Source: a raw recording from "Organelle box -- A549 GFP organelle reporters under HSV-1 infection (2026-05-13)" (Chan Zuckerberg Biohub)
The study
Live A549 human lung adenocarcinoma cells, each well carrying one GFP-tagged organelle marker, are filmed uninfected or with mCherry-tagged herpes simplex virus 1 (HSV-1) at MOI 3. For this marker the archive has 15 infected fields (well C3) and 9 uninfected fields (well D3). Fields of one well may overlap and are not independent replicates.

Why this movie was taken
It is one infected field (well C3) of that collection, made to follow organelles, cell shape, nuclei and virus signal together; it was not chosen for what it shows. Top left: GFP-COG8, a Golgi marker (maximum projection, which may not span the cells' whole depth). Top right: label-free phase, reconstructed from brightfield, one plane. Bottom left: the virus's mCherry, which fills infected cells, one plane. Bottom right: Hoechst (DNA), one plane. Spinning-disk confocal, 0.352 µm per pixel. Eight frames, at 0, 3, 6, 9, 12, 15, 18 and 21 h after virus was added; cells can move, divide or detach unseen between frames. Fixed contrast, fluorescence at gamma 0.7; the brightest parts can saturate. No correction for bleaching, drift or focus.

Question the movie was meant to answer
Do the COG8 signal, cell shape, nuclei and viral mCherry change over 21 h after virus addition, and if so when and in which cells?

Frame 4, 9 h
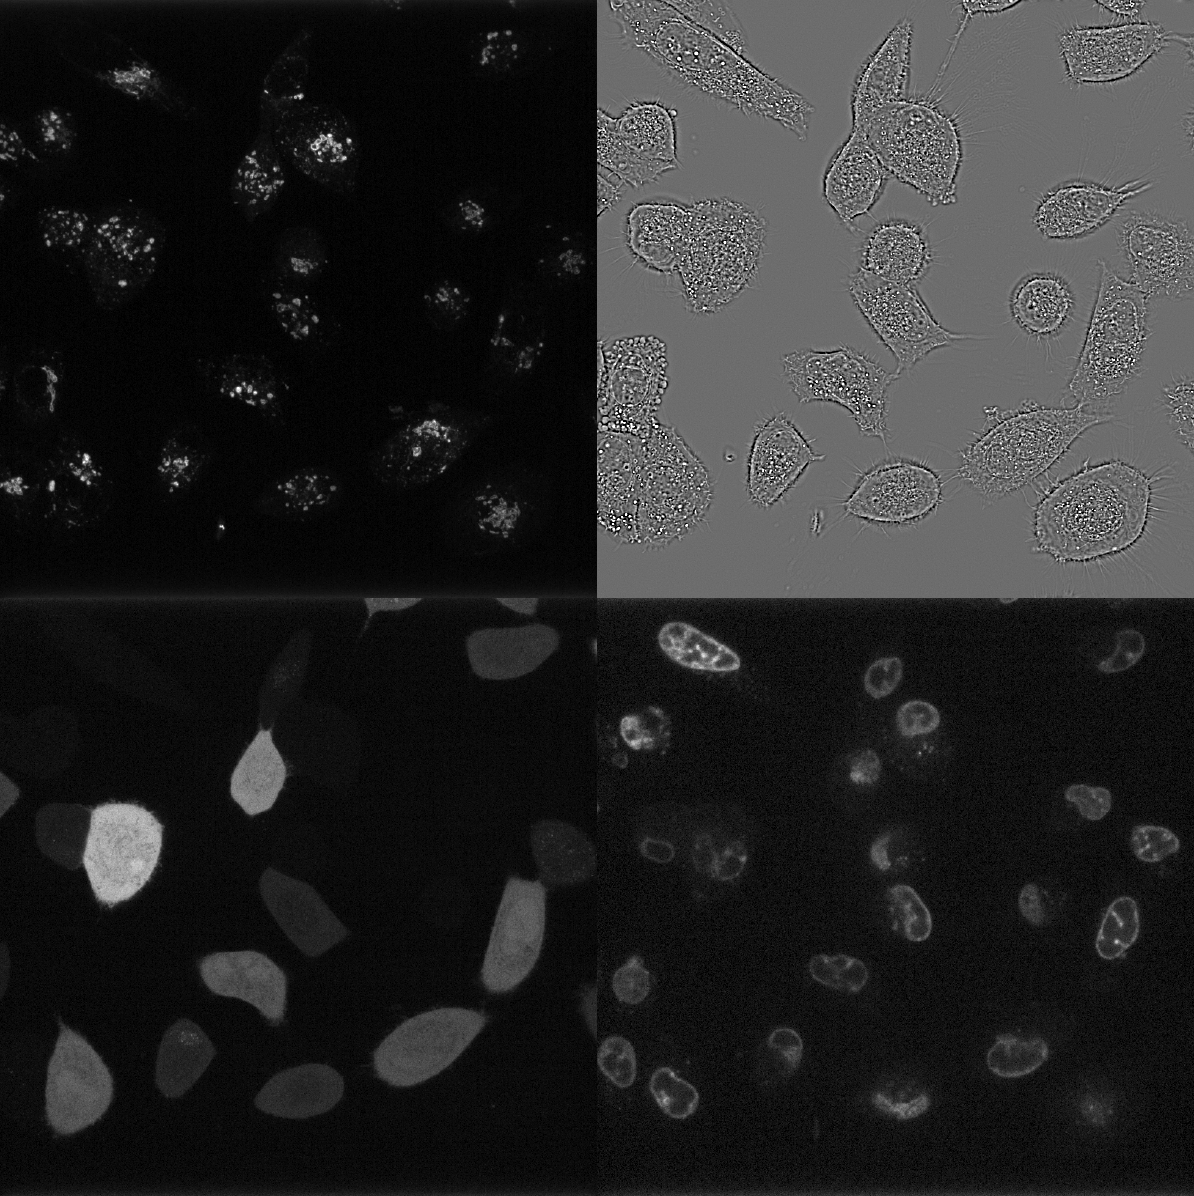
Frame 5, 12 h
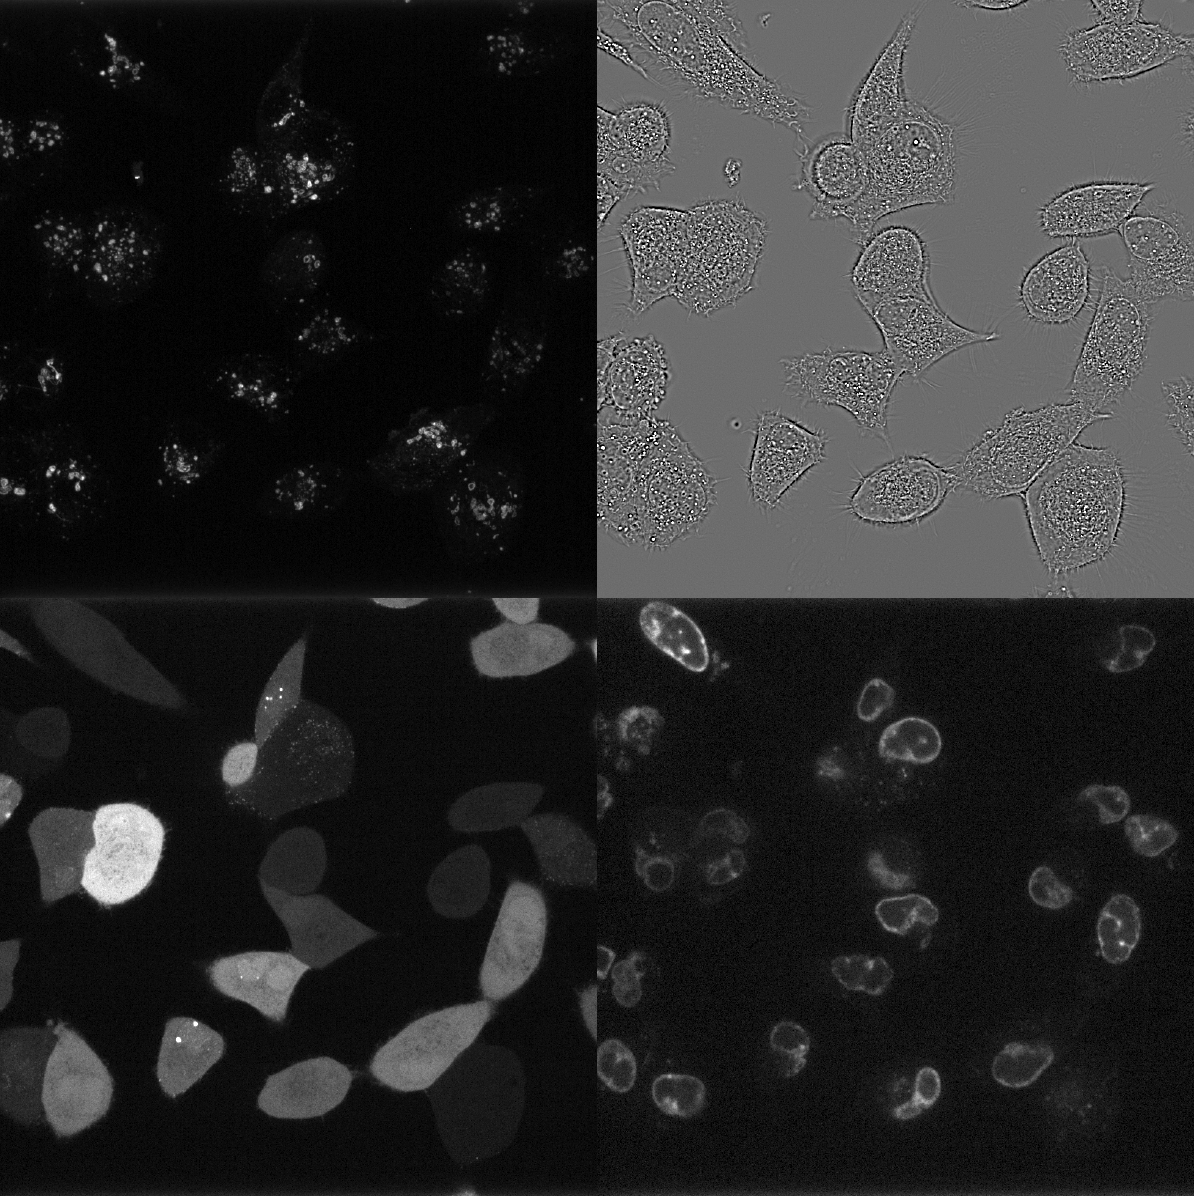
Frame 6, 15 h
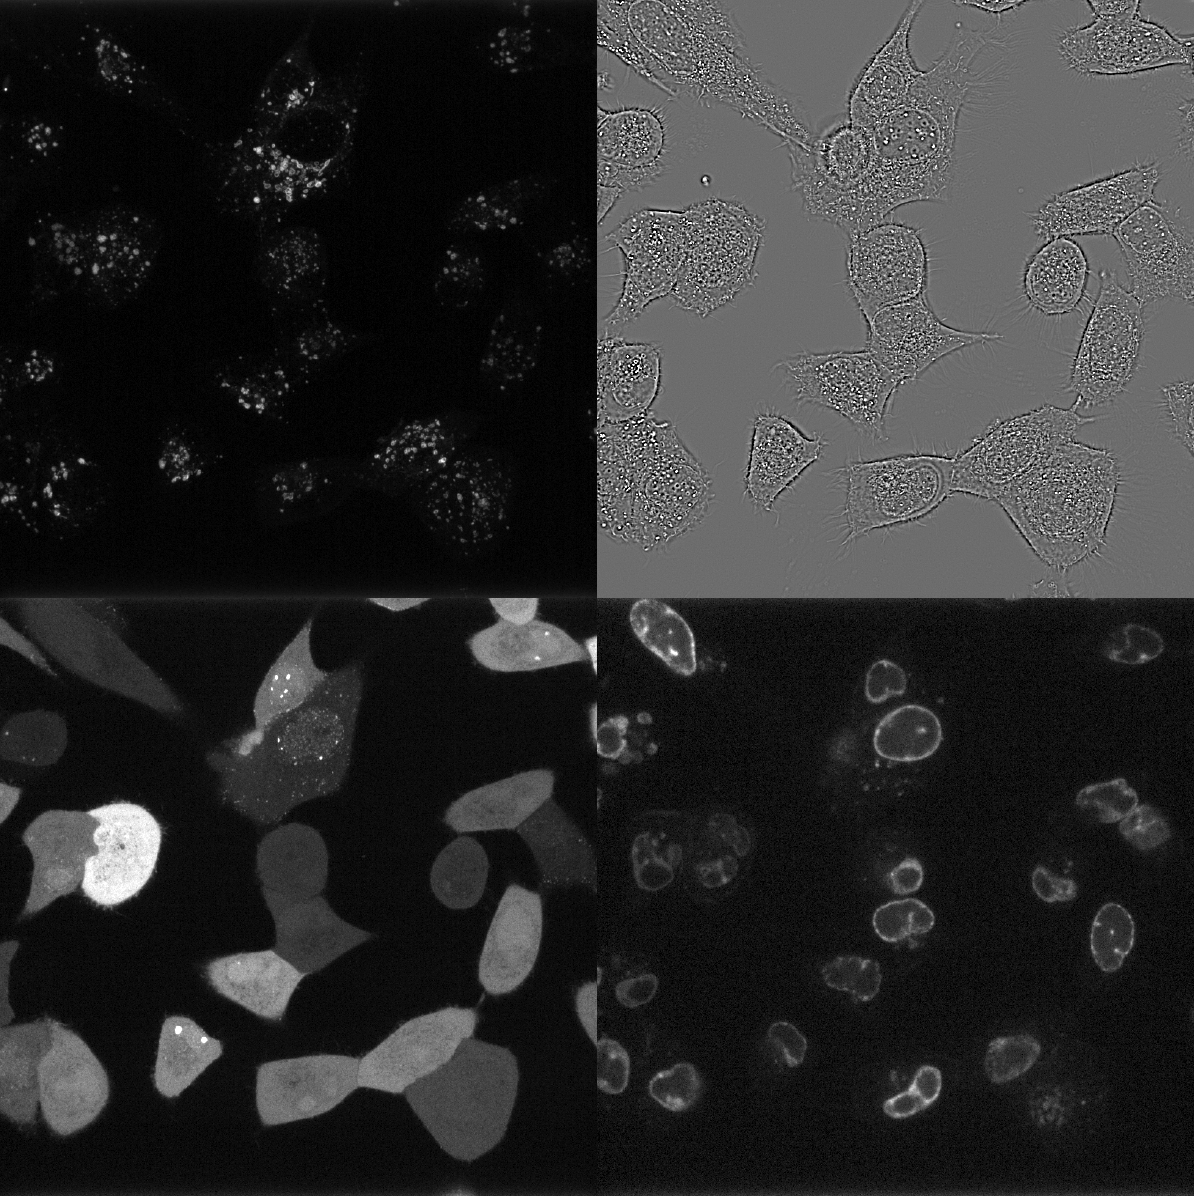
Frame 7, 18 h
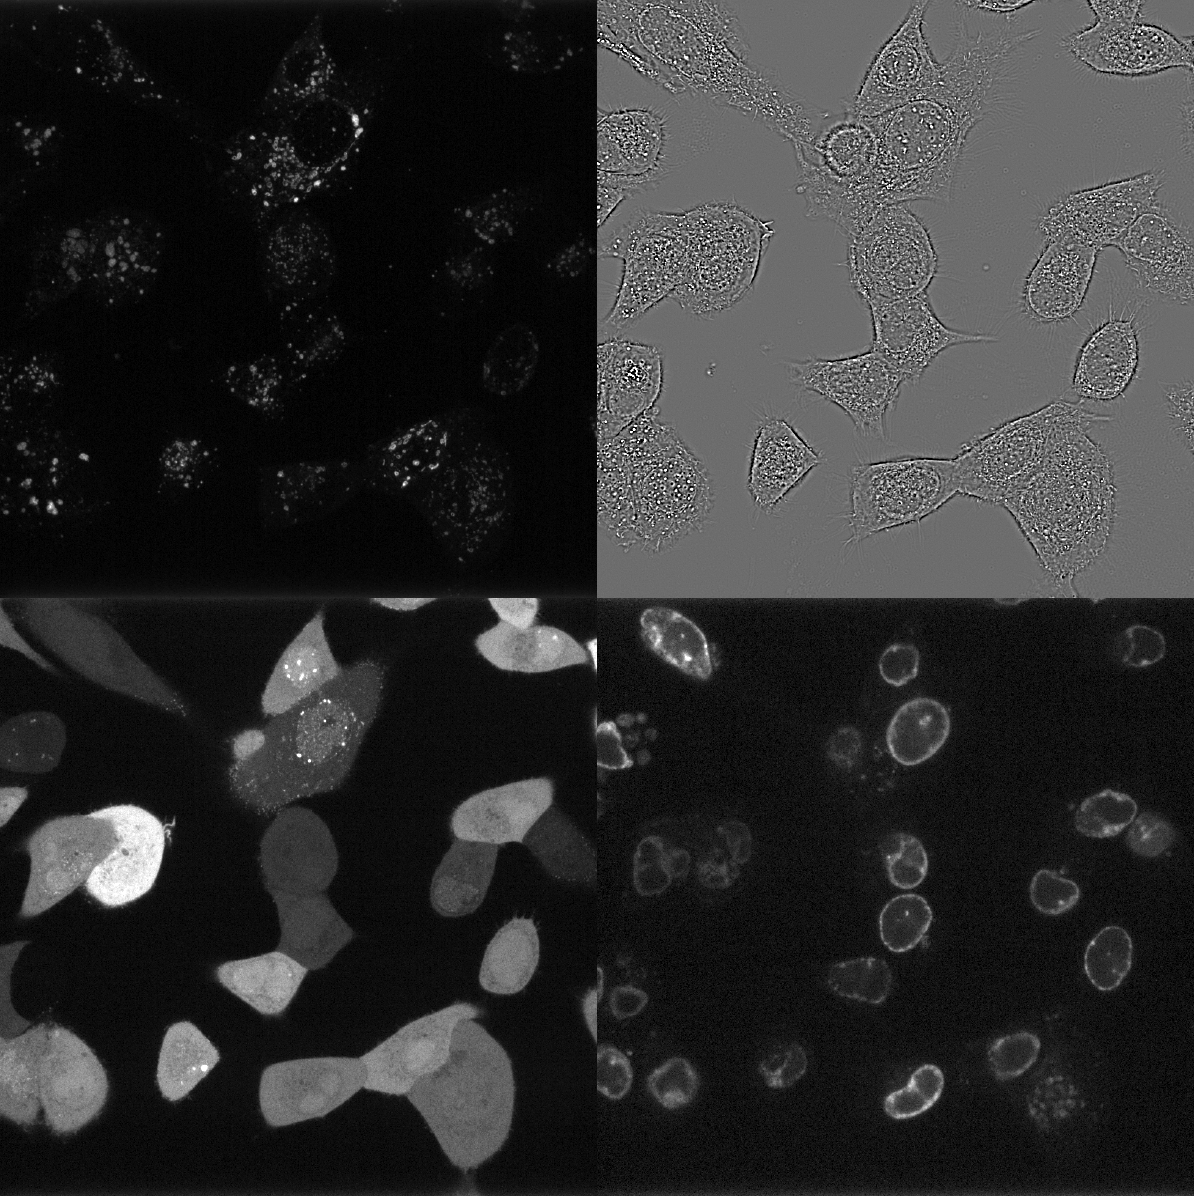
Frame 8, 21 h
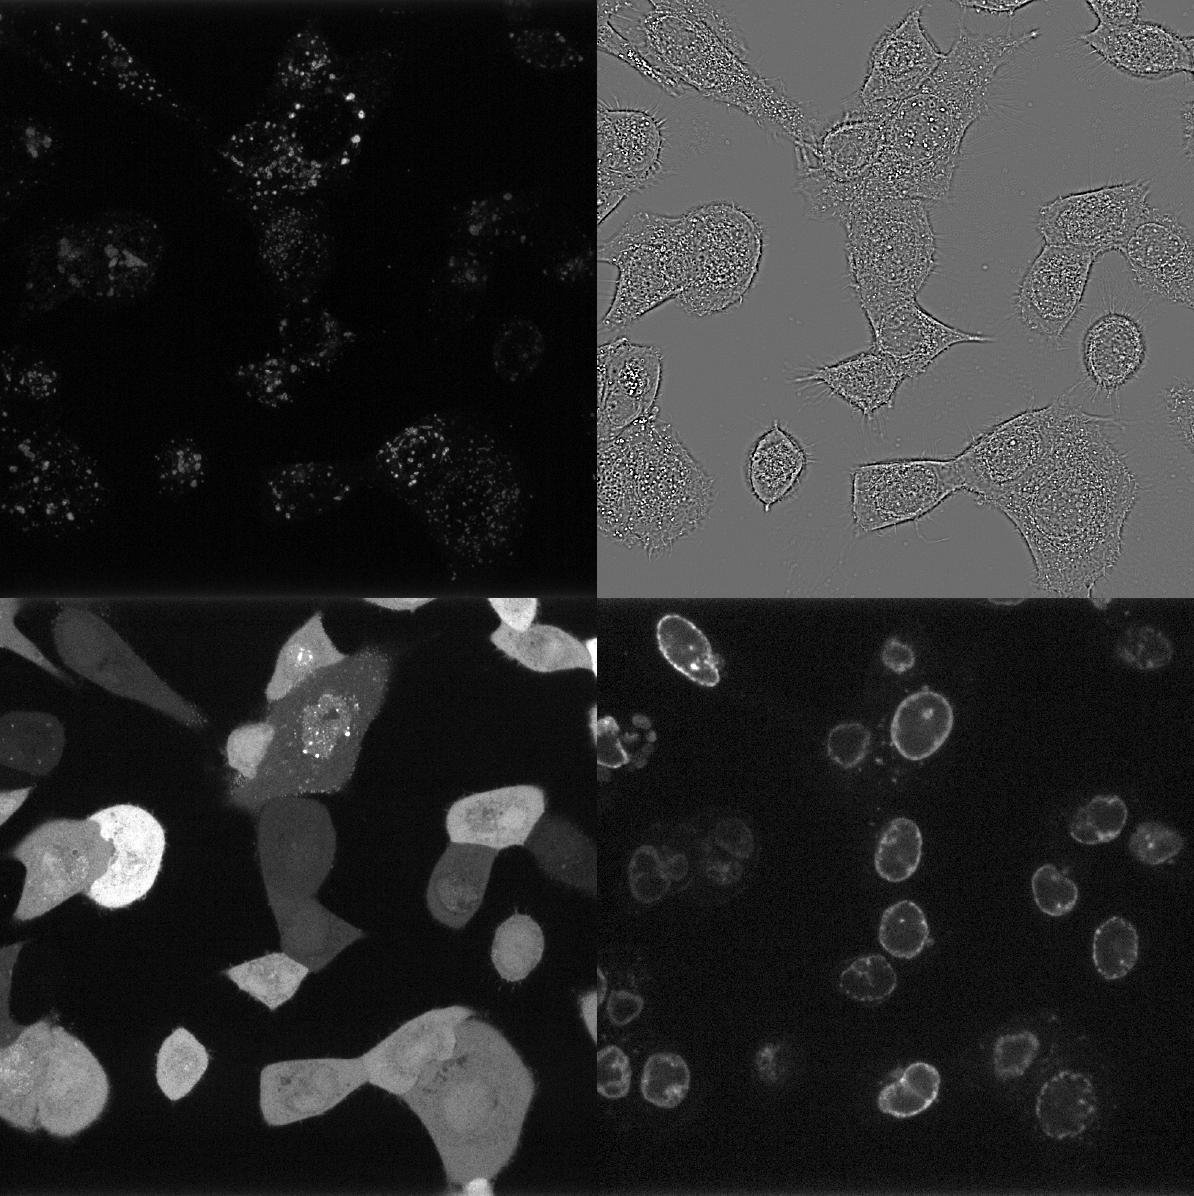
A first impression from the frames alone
A dim cell accumulates the most mCherry puncta, mainly over and around its cleared nucleus. Seen: this cell is barely filled at 9 h and has many fine puncta at 12 h. By 15 to 21 h, brighter puncta lie over and around the nucleus, with others along the margin, while its diffuse mCherry stays well below that of several neighbours. Brighter cells mostly lack such puncta, so reporter abundance alone does not explain them. Inference: possible explanations are reporter or viral protein assemblies in the nucleus or at its envelope, nuclear inclusion bodies, or vesicles above or below the nucleus in this flat cell. The nature of the reporter fusion is not stated, so they cannot be called capsids or virions.

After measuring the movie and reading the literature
Viral red dots build up inside infected nuclei
One weakly glowing herpes-infected cell fills with red dots, densest inside its nucleus; about one nucleus in seven in four infected fields is similarly dotted, as would be expected if the virus's red tag is attached to, or joins, the protein shells it builds there.

What cannot be tested comes first: the mCherry fusion is unnamed, and there is no capsid, lamin or LAMP1 stain and no mCherry z-stack, so the nature of the dots is inferred.

Herpes simplex virus builds capsids in the nucleus while host chromatin is pushed to its edge. The picked cell is dark at 6 h and faint at 9 h, then shows 13, 28, 43 and 42 dots at 12, 15, 18 and 21 h. At 21 h its nucleus has 17 dots, the next in that field 2, and its diffuse level (720) is below many neighbours. The observation stands for this cell.

Location needs correcting. Dots are densest inside the Hoechst ring (6.0 per 1000 px at 21 h; ring 3.8; cytoplasm 1.9), and interior dots are the brighter ones at 21 h (1862 vs 755, p 0.02). The margin excess is unsteady. mCherry and Hoechst are single planes, so projection cannot have stacked cytoplasmic vesicles over the nucleus, though optical section thickness is unknown. GFP is a projection and is used only for bleed-through. The field was the reader's pick; the counts below use every segmented nucleus.

Dotted nuclei (at least 5 spots) are 15 of 103 mCherry-positive nuclei in four fields at 21 h, and 16 of 103 at 18 h; uninfected 0 of 137 and 0 of 121. All infected fields come from one well.

Dimness is not special: at 21 h strong dots occur in 0 of 23 nuclei below 500, 5 of 27 at 500-1000 and 10 of 42 at 1000-1700. Reporter level matters a little (rho 0.34 at 18 h, 0.22 at 21 h, among nuclei below 1700). Injected strong dots are recovered in at least 47 of 48 trials up to that level but 0 of 48 at 2000-2500, so display gamma and saturation hide dots in the brightest cells; fine dots are hidden even earlier. 'Brighter cells lack puncta' is partly that.

Best explanation, about 70%: capsid-associated mCherry, probably VP26, in capsids or aggregates. One C_3_15 cell with dots around round nuclear compartments fits. Against it are the strong diffuse fill and the few dotted nuclei. Capsid-free aggregates or another fusion remain at about 20%. Some cytoplasmic dots coincide with Hoechst and may be other bodies.

The nearest paper, PMC8673650, already shows VP26-mCherry dots in Hoechst-cleared nuclei without envelope enrichment, and PMC3432071 shows the grainy-to-aggregate spread. Nothing new in kind is left; it is a caution that whole-cell mCherry does not report nuclear dots.

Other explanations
(1) Free mCherry or another viral fusion in nuclear inclusions or capsid-free aggregates: about 20%. For: diffuse fill; published tagged-VP26 aggregates often lack capsids. Against: dots around nuclear compartments, in one cell only. Not separable by these images.
(2) Lysosomal/autophagic vesicles above or below the nucleus: about 7% for nuclear dots; open for cytoplasmic ones. Against: single plane, interior densest in this cell. For some cytoplasmic dots: they coincide with Hoechst at 15, 18 and 21 h (z 2.7, 2.8, 2.3) and with GFP once (15 h, z 2.1), which would fit autofluorescent or lysosomal bodies.
(3) Bleed-through: about 2% for nuclear interior dots. Interior spots show no GFP or Hoechst excess (21 h z -1.0, -1.0), uninfected nuclei 0 of 137. At the rim, GFP coincidence was z 2.2 at 18 h (5 spots) but -2.0 at 15 h and -0.4 at 21 h, so undecided for those few.
(4) Dots simply following reporter level: not a simple proportionality, but not independent either. Strong spots, visible range <1700: rho 0.34 (p 0.001, 94 nuclei) at 18 h and 0.22 (p 0.035, 92) at 21 h; all spots, 0.23 (p 0.017) and 0.01. Thickness was not corrected.
(5) Dimness as the special feature: rejected. At 21 h >=3 strong spots in 0 of 23 nuclei below 500, 5 of 27 at 500-1000, 10 of 42 at 1000-1700.

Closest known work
Nearest: PMC8673650 (passages opened): HSV-1 VP26-mCherry, Hoechst, live spinning disk, Vero, 4/8/12 h; capsids mostly in chromatin-poor central nucleus, never enriched at the envelope. Same: red dots inside a Hoechst-cleared nucleus, rim not denser than interior. Differs: A549, to 21 h, 0.352 µm pixels, tag unknown here.
PMC3432071 (passages opened): nuclei classed none/single/grainy/aggregate, varying with tag, cell type and time; aggregates often without capsids. Same: fine-to-coarse nuclear dots and cell-to-cell spread. Differs: mainly fixed cells.
PMC4664988 (passages opened): review; 'assemblons' as dead-end capsid-protein aggregates.
PMC7948757 (passages opened): eYFP-VP26/gM-mCherry HSV-1, timing of capsid egress vs Golgi fragmentation; other question.
PMC6832731, PMC5473834 (abstract openings only): chromatin marginalisation and capsid location.
Left as new: nothing in kind; only the A549, 21 h setting and a per-nucleus dot-vs-reporter count in one well.

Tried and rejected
Rim enrichment: density lower than interior, and rim spots not brighter. Margin accumulation: unsteady. Strict independence of dots and reporter: refuted, weak positive correlation once blind cells are left out. Bleed-through for interior dots. Phase-dense substrate: inconsistent between fields. First uninfected control required mCherry fill and could only give zero; replaced by an amplitude test. My earlier statement of 'two false peaks per frame' was wrong; it is 1-17. 9 h outline failed; first overlay spoiled by 8-bit wrap (redone in 9); injection runs failed and a check's printout was cut by warnings; repeated in 27 and 32. Nuclear segmentation splits or merges some nuclei: counts are per segmented nucleus, include multinucleate cells, and edge-touching nuclei are in a check but not a check.

